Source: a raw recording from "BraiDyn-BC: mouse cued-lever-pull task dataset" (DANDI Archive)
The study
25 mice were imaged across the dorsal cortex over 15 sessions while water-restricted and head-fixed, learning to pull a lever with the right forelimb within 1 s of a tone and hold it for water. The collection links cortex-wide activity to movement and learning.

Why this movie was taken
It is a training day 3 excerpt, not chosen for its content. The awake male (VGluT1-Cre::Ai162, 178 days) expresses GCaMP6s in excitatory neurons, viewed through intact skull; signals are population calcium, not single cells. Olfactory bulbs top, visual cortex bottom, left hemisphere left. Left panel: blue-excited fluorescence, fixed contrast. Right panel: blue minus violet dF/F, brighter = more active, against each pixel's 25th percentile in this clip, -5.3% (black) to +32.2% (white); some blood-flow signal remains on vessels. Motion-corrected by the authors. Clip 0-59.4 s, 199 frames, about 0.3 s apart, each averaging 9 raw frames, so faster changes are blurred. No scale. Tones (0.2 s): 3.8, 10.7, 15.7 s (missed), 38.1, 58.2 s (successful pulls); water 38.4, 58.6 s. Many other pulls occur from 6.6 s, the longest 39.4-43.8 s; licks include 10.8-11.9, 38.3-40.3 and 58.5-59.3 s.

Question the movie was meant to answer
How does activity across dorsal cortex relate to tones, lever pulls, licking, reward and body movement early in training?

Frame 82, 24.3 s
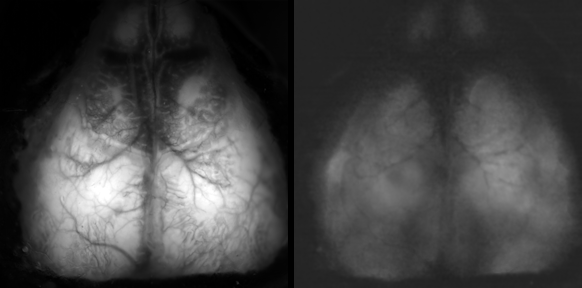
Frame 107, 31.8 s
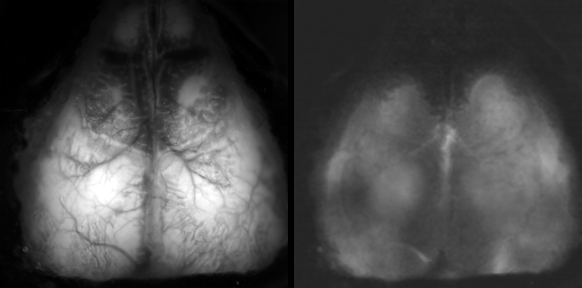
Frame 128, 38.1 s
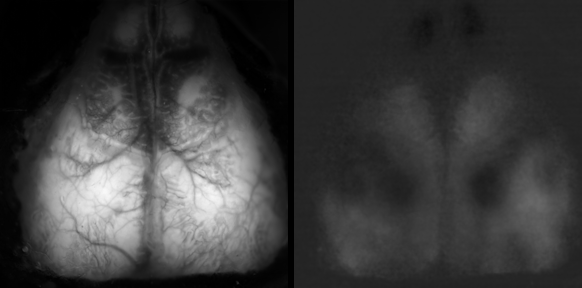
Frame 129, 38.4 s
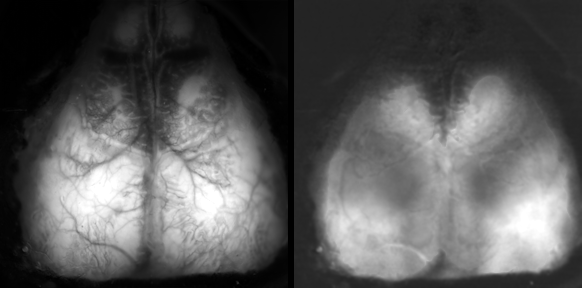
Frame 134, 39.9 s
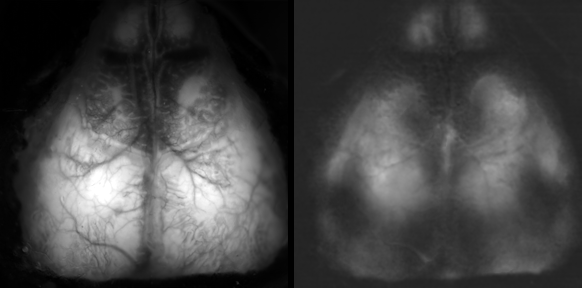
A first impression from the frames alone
Olfactory bulbs drop below reference just before several pulls and bursts. Seen: both bulbs are dark at 23.7 s (pull 23.8 s), 38.1 s (burst 38.4 s), 54.0 s (burst 54.3 s) and 57.6 s (burst 58.2 s), and also at 30.3 s about 1 s before a pull. At 38.1 and 54.0 s the dip coexists with rising frontal cortex, so it is not global dimming. The notes say only that the bulbs 'stay out'. Established: bulb activity is strongly coupled to breathing. Inference: the mouse may slow its breathing or pause sniffing while bracing or preparing, and the bulbs may then be an indirect readout of readiness. Bulb dips at 50.7 and 55.8 s, not directly followed by a pull, weaken specificity.

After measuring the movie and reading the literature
Smell centres quieten at rest, brighten after movement
In five clips from four awake mice, the olfactory bulbs faded during rests (44 of 45) and brightened after a pull or lick bout began (55 of 61), so a dark bulb before a pull is mostly explained by the rest before it; preparation was not shown.

The bulbs do go dark before several pulls, but readiness is not shown. The test it most needs, a breathing record, could not be run; the best available, comparing still moments with and without an imminent movement, supported it in only one of five awake clips.

The dips are real. Both bulbs fall together (r 0.90) to about -3%, far outside background noise (sd 0.009%), at the reported frames, and raw blue shows the same trace. Two supposed exceptions are not exceptions: the 50.7 s dip runs into the pull at 51.7 s, and the 55.8 s dip continues unevenly to 58.5 s. Yet only 9 of 17 pulls in this clip, and 37 of 61 bouts over five clips, start from a bulb below reference. The reference is the 25th percentile, so about a quarter of frames must lie below it. Central parietal cortex is not below reference at 38.1 or 54.0 s.

The pattern repeats in four of four other awake clips, from this mouse and three others. A slow rest-movement cycle accounts for most of it. The bulb rises after bout onset in 55 of 61 bouts, peaks later than cortex in 52, and ends long rests below that rest's mean in 44 of 45. A pull after a rest therefore tends to start from a low bulb, and the lag behind cortex allows frontal cortex to brighten while the bulb is still dark. The task adds to this: a pull between trials delays the tone by 3-4 s, and the bulb is below its clip mean before 23 of 25 tones, before the tone is heard.

Several results go the other way. Past cortex, in a weak linear model, leaves a small extra deficit before movement in four of five clips. Matched differences are negative in all five, though significant in one. The bulb is still falling at the end of 36 of 45 rests, which fits slow decay or gradual preparation. In the main clip, recorded movement alone predicts the bulb poorly (r 0.22). In mouse #63 the bulb was lower before responded than missed tones (p 0.005), but with only rested tones this is 7 against 2, p 0.11, and p 0.49 over all clips. A modest preparatory effect is not excluded.

Slow breathing at rest and sniffing afterwards is a likely cause, since sniff bursts sum into slow bulb rises even in clean air, but it is inference. The source paper already describes pull-aligned bulb activity matching pupil dilation. Nostril video and full sessions, matched for stillness, would decide.

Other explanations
1. READINESS OR BREATH-HOLD BEFORE ACTION (the reader's idea). Decisive test, matched on time since cortex was active: -0.58, -2.60, -0.97, -0.97, -0.28; p 0.21, 0.00, 0.16, 0.23, 0.43, so 1 of 5. Tone test: in mouse #63 the bulb was lower before 7 responded than 5 missed tones (p 0.005; all clips 19 v 6, p 0.017; cortex p 0.69). Restricted to tones at least 3 s after the last recorded pull or lick it is 7 v 2, p 0.11, and 16 v 3 over all clips, p 0.49; outside mouse #63 the single miss had the lowest bulb (z -1.70). Respiration test: cannot be run. Lagged-cortex residuals (4/5) are in its favour. About 0.1 to 0.15 in some weak form.
2. BLOOD FLOW OR BLUE-VIOLET SUBTRACTION. Raw blue agrees (r 0.983-0.997 in awake clips), and greater blood volume after movement should dim, not brighten, the bulb (inference). Violet was not available, so a slow vascular contribution, possibly to the lag too, is not excluded. About 0.07.
3. MOTION, SCATTERED CORTICAL LIGHT OR DISPLAY SCALING. Flat background (sd 0.009%), dip confined to the bulbs, opposite sign to cortex at 38.1 and 54.0 s. The 25th-percentile reference produces the 'below reference' wording but not the timing. About 0.03.

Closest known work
Nearest: PMC12307678 (opened): same dataset, pull-aligned bulb signal said to match pupil dilation. Left as new: only the description of the pre-pull trough, the 0.3-0.6 s lag behind cortex and the matched tests. PMC3610170 (opened at passages): calcium imaging of bulb output neurons in awake head-restrained mice; sniff bursts summate into slow global rises, even in clean air, predictable from sniff timing; no lever task or pull alignment. PMC7378796 (opened at passages): bulb neurons lock to breathing without odour; differs in time scale and task. PMC9671502 (opened at passages): self-initiated lever pulls in widefield mice, with quiescence lockouts as controls; no passage came back for bulb or breathing terms. PMC7707822 (not opened; abstract only): breathing rate rises during running in mice.

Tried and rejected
Pull-aligned averages against shifted times: low in 5/5 awake clips, but this null does not control for stillness. Dips ending at a recorded pull or lick: 39/40, partly circular. Recorded movement within about 2.5 s before bulb peaks: 63/64 (exception 49.8 s in other2), but movements are frequent and no null was run, so not used as evidence. Matching on elapsed time since a recorded pull or lick: 5/5 negative on average, mixed beyond 2 s. Matching on cortical quiet: 1/5. Lagged-cortex residuals: 4/5, poor fit. Hit versus miss before tones: p 0.005 in mouse #63, gone after keeping only rested tones.
PROCESSING. Averaging 9 raw frames blurs both regions equally, so should not create the later bulb peak, but limits lags to about 0.3 s and hides single sniffs. The percentile reference makes about a quarter of frames negative in any clip. Violet subtraction did not create the trace, since raw blue matches. The clips are one-minute excerpts, so long-session trends and rare trial types are not sampled. Not testable here: respiration, pupil, face video, violet channel, full sessions.

